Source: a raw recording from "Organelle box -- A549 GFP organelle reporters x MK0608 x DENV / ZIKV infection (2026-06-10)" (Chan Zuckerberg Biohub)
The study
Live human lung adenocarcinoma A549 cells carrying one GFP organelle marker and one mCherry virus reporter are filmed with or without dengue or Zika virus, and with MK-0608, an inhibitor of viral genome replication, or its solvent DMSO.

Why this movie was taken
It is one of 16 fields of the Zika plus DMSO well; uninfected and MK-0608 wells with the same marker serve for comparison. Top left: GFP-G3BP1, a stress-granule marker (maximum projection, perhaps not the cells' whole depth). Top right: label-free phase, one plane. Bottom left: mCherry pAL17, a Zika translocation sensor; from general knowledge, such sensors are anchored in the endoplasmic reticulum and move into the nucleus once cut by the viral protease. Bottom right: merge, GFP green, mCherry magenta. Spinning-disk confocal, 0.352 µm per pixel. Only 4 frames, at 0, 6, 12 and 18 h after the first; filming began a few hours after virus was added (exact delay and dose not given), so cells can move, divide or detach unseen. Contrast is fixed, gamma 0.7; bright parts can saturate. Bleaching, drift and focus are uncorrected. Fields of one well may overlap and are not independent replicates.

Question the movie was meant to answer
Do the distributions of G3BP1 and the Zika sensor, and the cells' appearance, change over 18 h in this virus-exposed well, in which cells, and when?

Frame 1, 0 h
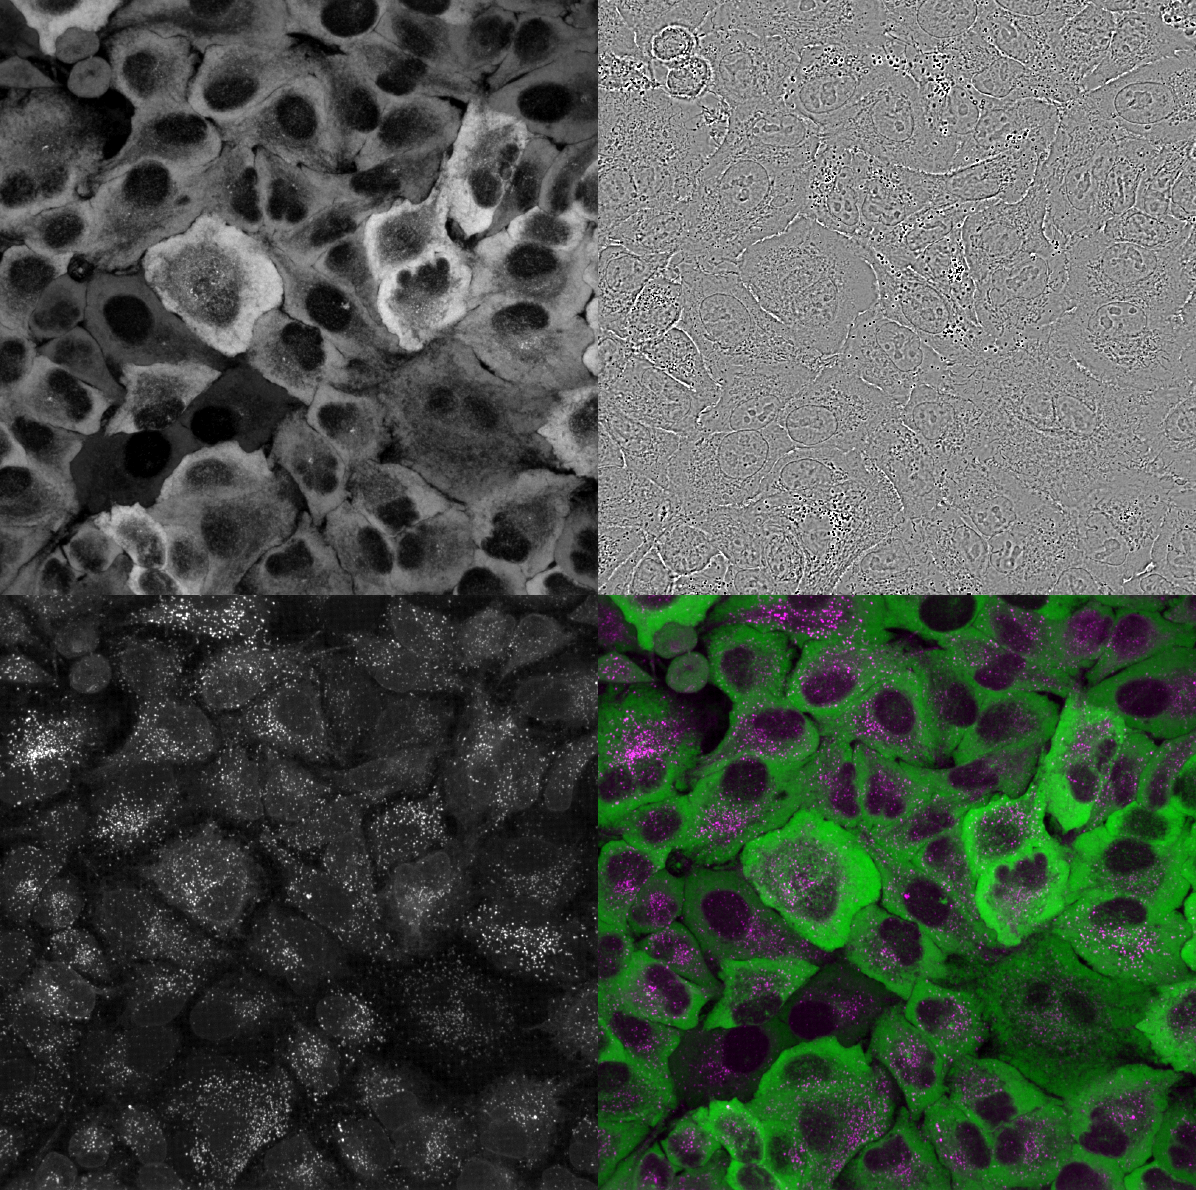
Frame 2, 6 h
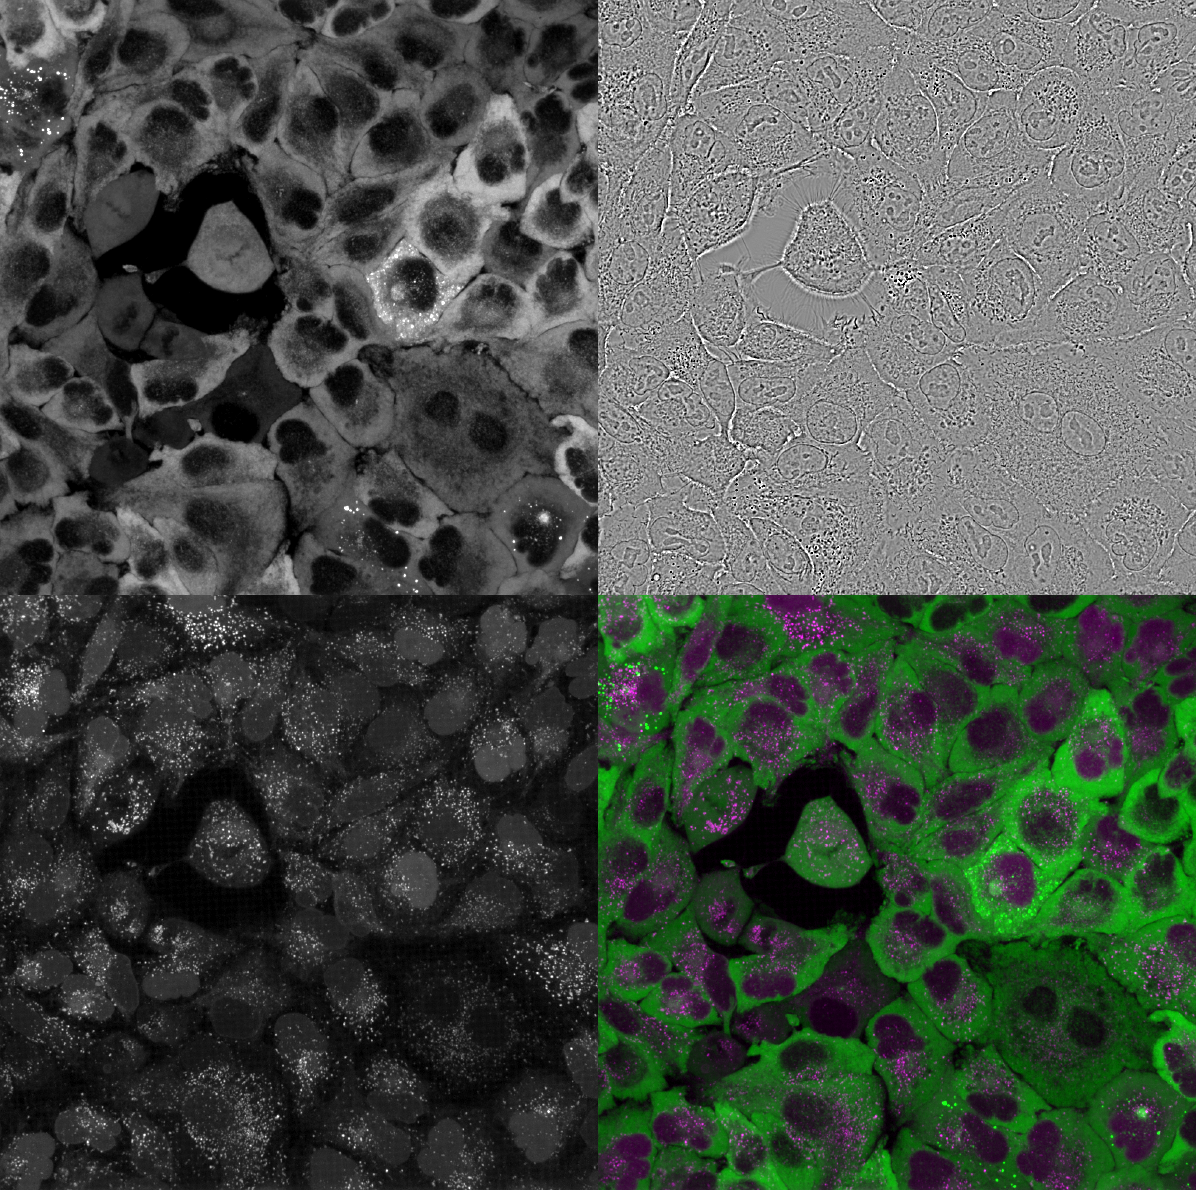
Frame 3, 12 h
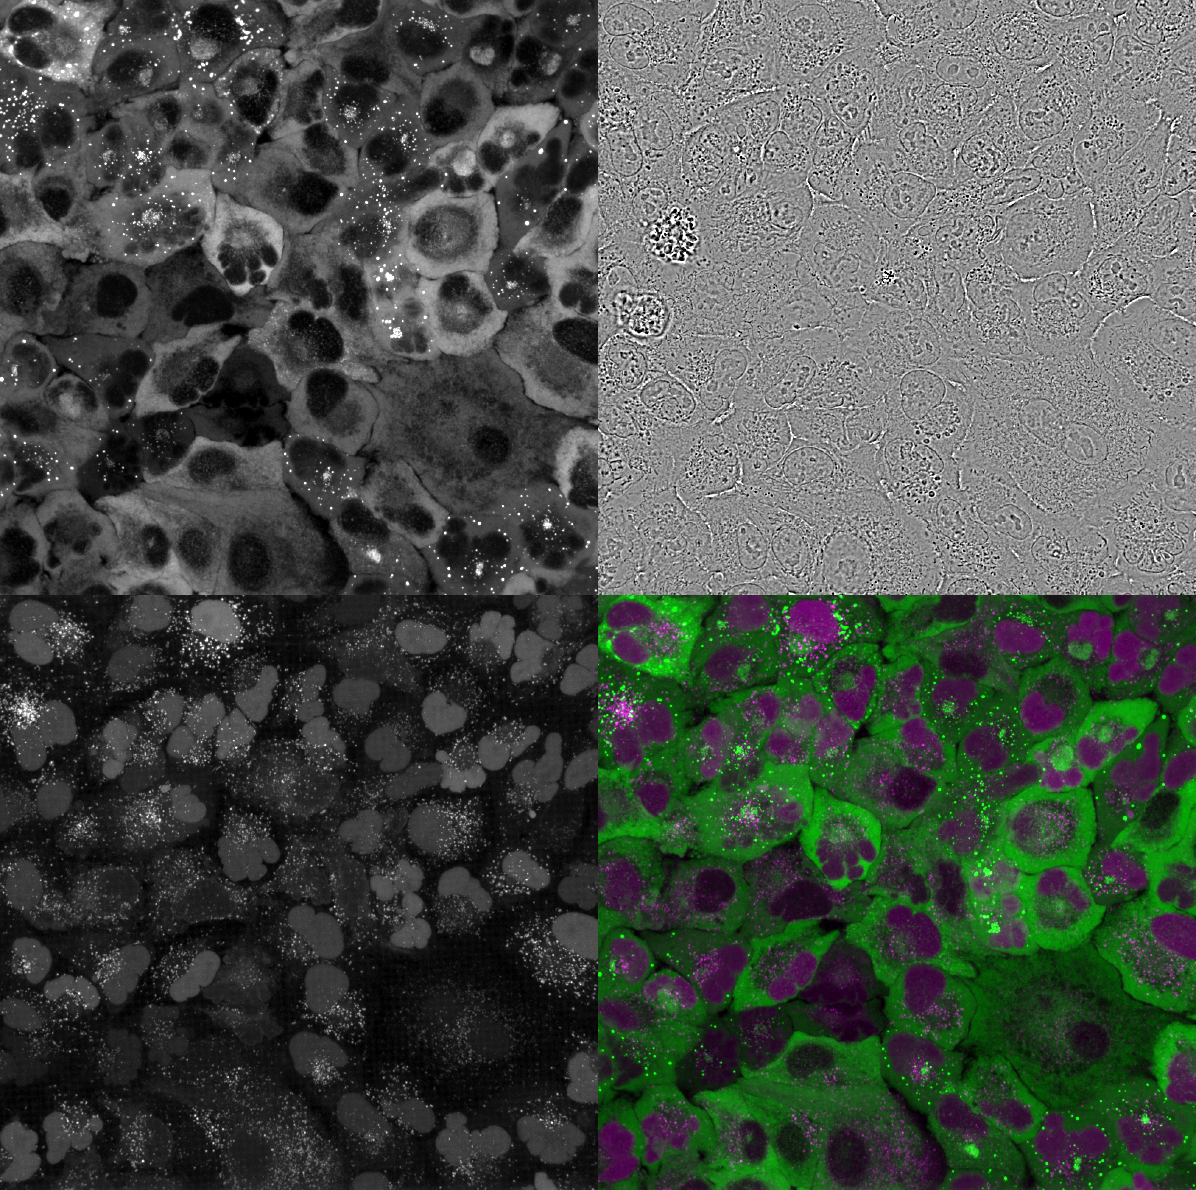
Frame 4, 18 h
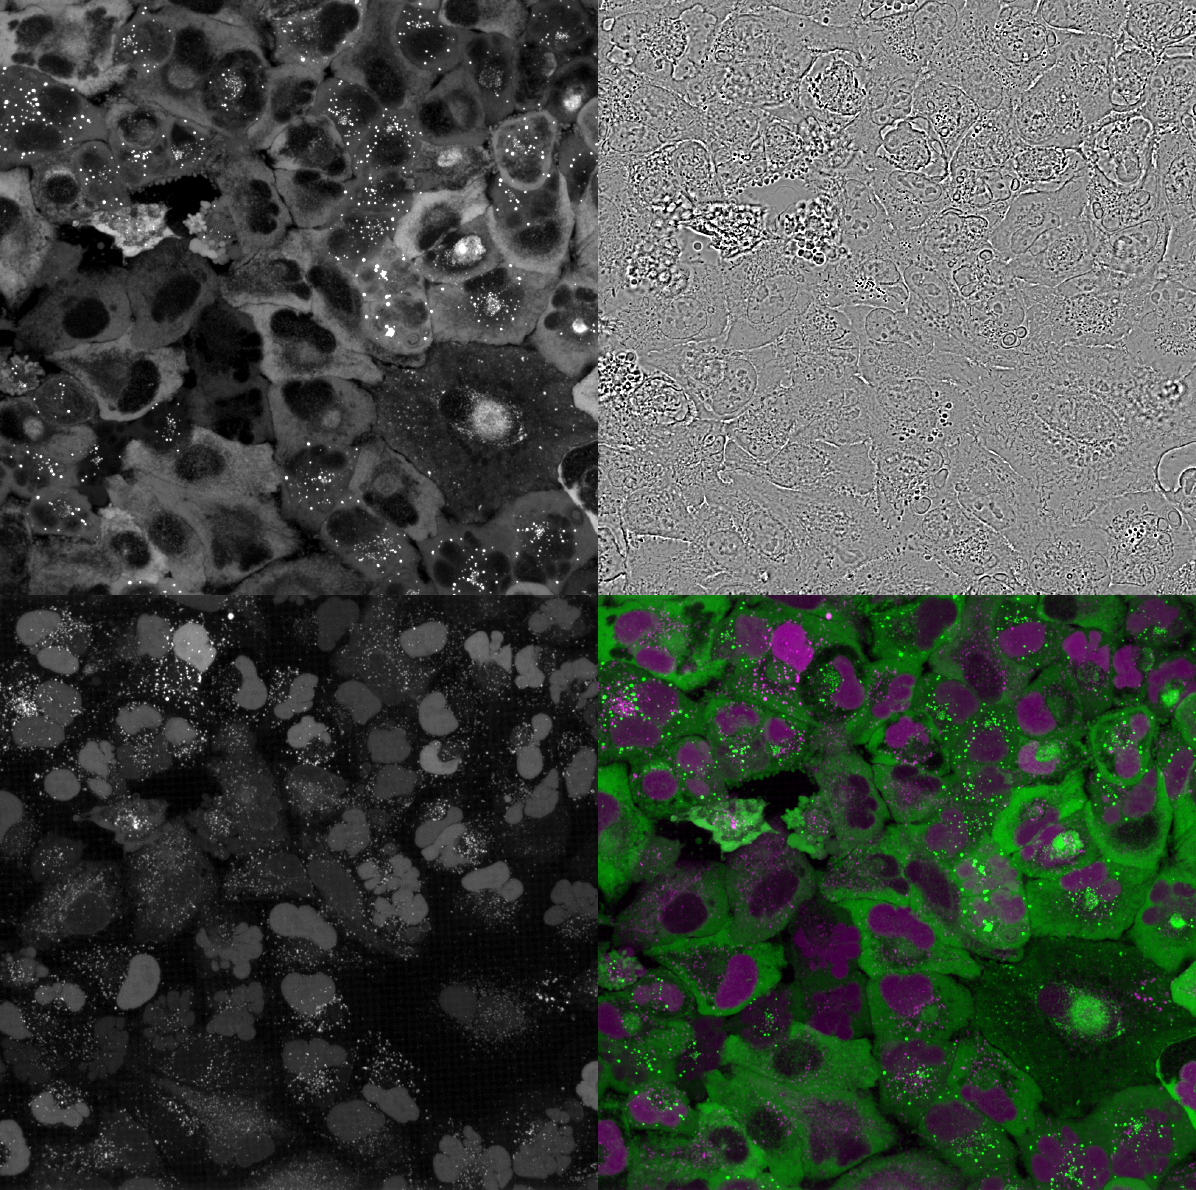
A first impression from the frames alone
One site passes from mitosis to a deeply lobed nucleus to cell death, suggesting that division during infection may go wrong. At 6 h a cell with a metaphase-like chromosome plate sits alone in a gap. At 12 h the gap is closed, and nearly the same place holds a G3BP1-bright cell whose nucleus is split into many small lobes and pushed to one side, next to a granule-bearing cell. At 18 h that place holds a gap bordered by shrunken, blebbed remnants. The notes treat the early gap as benign rounding and the late gap as death, without linking them. In other work Zika disturbs mitosis in some cell types, so failed chromosome segregation, multilobed nuclei and then death is a possible chain. The identity link is inference: six-hour gaps allow neighbours to move in, and lobed nuclei also exist at 0 h and in uninfected wells.

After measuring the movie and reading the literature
Division, lobed nucleus, death: chain not shown
At one spot in a Zika-exposed cell sheet a dividing cell, then a cell with a lobed nucleus, then dying cells appear in turn, but at least two cells were dividing there, lobed nuclei were not measurably rarer without virus, and six-hour gaps hide who descends from whom, so the pictures do not show that infection made a division go wrong.

The deciding test, following the mitotic cell to its descendants, cannot be done with frames six hours apart. What follows is therefore a comparison of populations and places.

What is seen, at one site in one movie: a large bright G3BP1 cell at 0 h; a rounded cell with a chromosome plate in a gap at 6 h; a cell with a many-lobed, sensor-positive nucleus beside a granule-bearing cell at 12 h; two blebbed remnants by a new gap at 18 h. The first reader missed a second metaphase cell at the gap's left edge, and a dim pair below that looks freshly divided. Two dim, living cells remain below the site at 12 and 18 h, probably that pair, though this link has the same gap in time. G3BP1 brightness cannot say which parent gave which cell.

The lobed nucleus is weak evidence of a failed division. At 12 h, 67 of 149 nuclei in three Zika fields and 41 of 94 in two uninfected fields count as lobed; for deep lobing it is 13 of 149 and 8 of 94. Among nuclei in Zika fields, 51 of 107 sensor-positive and 16 of 42 sensor-negative were lobed, a lean towards the virus that is not significant. The measure is crude, and a projection can exaggerate lobes.

Death is not confined to this site: about 5 to 7 blebbed bodies stand in each of the three Zika fields at 18 h and none is clear in two uninfected ones, counted by eye without blinding. Lobed nuclei did not precede dying texture more often than others, 5 of 67 against 4 of 82, but this test missed the target site itself and settles little.

Some evidence leans the other way. The central plate is Y-shaped. Of nine mitoses enlarged, the two multipolar-looking ones were both in virus-exposed wells, 2 of 5 against 0 of 4. One of these, with MK-0608, was a cell already binucleate at 0 h that later had three nuclei and looked alive. Too few events exist to link either to virus, and I found no such plate without virus here. Multipolar division of binucleate cells without virus is published.

I put no single line of descent at about 70%, descent with a spontaneous bad division and separate viral death at 22%, and an infection-caused failed division at 8%. Cause and mechanism are untested. The nearest papers already report Zika-induced failed mitosis and multilobed nuclei in neural progenitors; only the cell type would be new. The dataset has no paper. A DNA marker and frames every few minutes, in infected and uninfected wells, would decide.

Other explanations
1. Infection-caused failed division, lobed daughter, death (first reader): about 8%. For: Y-shaped plate; position; sensor-positive lobed cell; 2/5 vs 0/4 odd plates; 48% vs 38% lobing by sensor. Against: no excess of lobing over uninfected at three thresholds. Untested: identity, sensor status at mitosis (no nucleus to read).
2. Descent is real, but the odd division is spontaneous in a large, perhaps polyploid cell, and death is due to infection: about 22%. For: very large cell at 0 h; in D6_4 a cell already binucleate at 0 and 6 h has an X-shaped plate at 12 h and three nuclei at 18 h, one event. Against: that well is virus-exposed and 30/54 nuclei are scored sensor-positive by 18 h, so it is no virus-free control; no multipolar plate was found among 4 uninfected mitoses.
3. A perinuclear viral compartment indents the nucleus. May add to any of these, no separate share. For: lobes face a round pale zone; asymmetric Zika vesicles in A549 are published (PMC13288479). Against: similar geometry uninfected.
4. Drift, splicing or saturation: below 2% as a cause of the images themselves. Projection overlap could exaggerate lobes; not testable without the stack.

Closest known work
Nearest: PMC9093132 (passages opened). Zika induces mitotic catastrophe with multilobular nuclei in human neural progenitors; gross nuclear abnormality less frequent and severe in U-2 OS, Vero and HEK293. Same: infection, failed segregation, multilobed nuclei. Differs: cell type, mock controls. Left as new: only the cell type (A549), and this movie does not establish it.
PMC5180086 (passages opened): H2B-mCherry filming every 10 min of Zika-infected neural progenitors shows multipolar division, lagging chromosomes and progeny death above mock. Same chain, properly filmed.
PMC3208627 (passages opened): drug-induced binucleate cells enter mitosis and can divide multipolarly without virus; like the D6_4 event, but no infection.
PMC13288479 (passages opened): asymmetric Zika replication vesicles beside the nucleus in A549; concerns the pale zone, not mitosis.
PMC10308086 (passages opened): post-mitotic nuclear shape; background only.
PMC13325660 (abstract only): spontaneous, survivable multipolar mitosis in cancer cells.

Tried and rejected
First lobed-nucleus count outlined gaps and cell borders; replaced by a stricter one, which still misses some deep lobes in granular cells and includes some gaps. Whole-field phase texture followed focus and was high even in an uninfected field, so it cannot count death. The local texture follow-up is insensitive: it misses the target site. Phase registration was meaningless. Integrated GFP is not conserved on rounding (4543, then 1332, then 1501 and 1813 units), so it fails as a lineage tag. Sensor level in the 0 h cell was unusable because puncta overlie the nucleus. D6_4 was rejected as a virus-free control. My statement that the dim pair is one tracked lineage was weakened: it has the same 6 h identity gap as the chain it argues against.

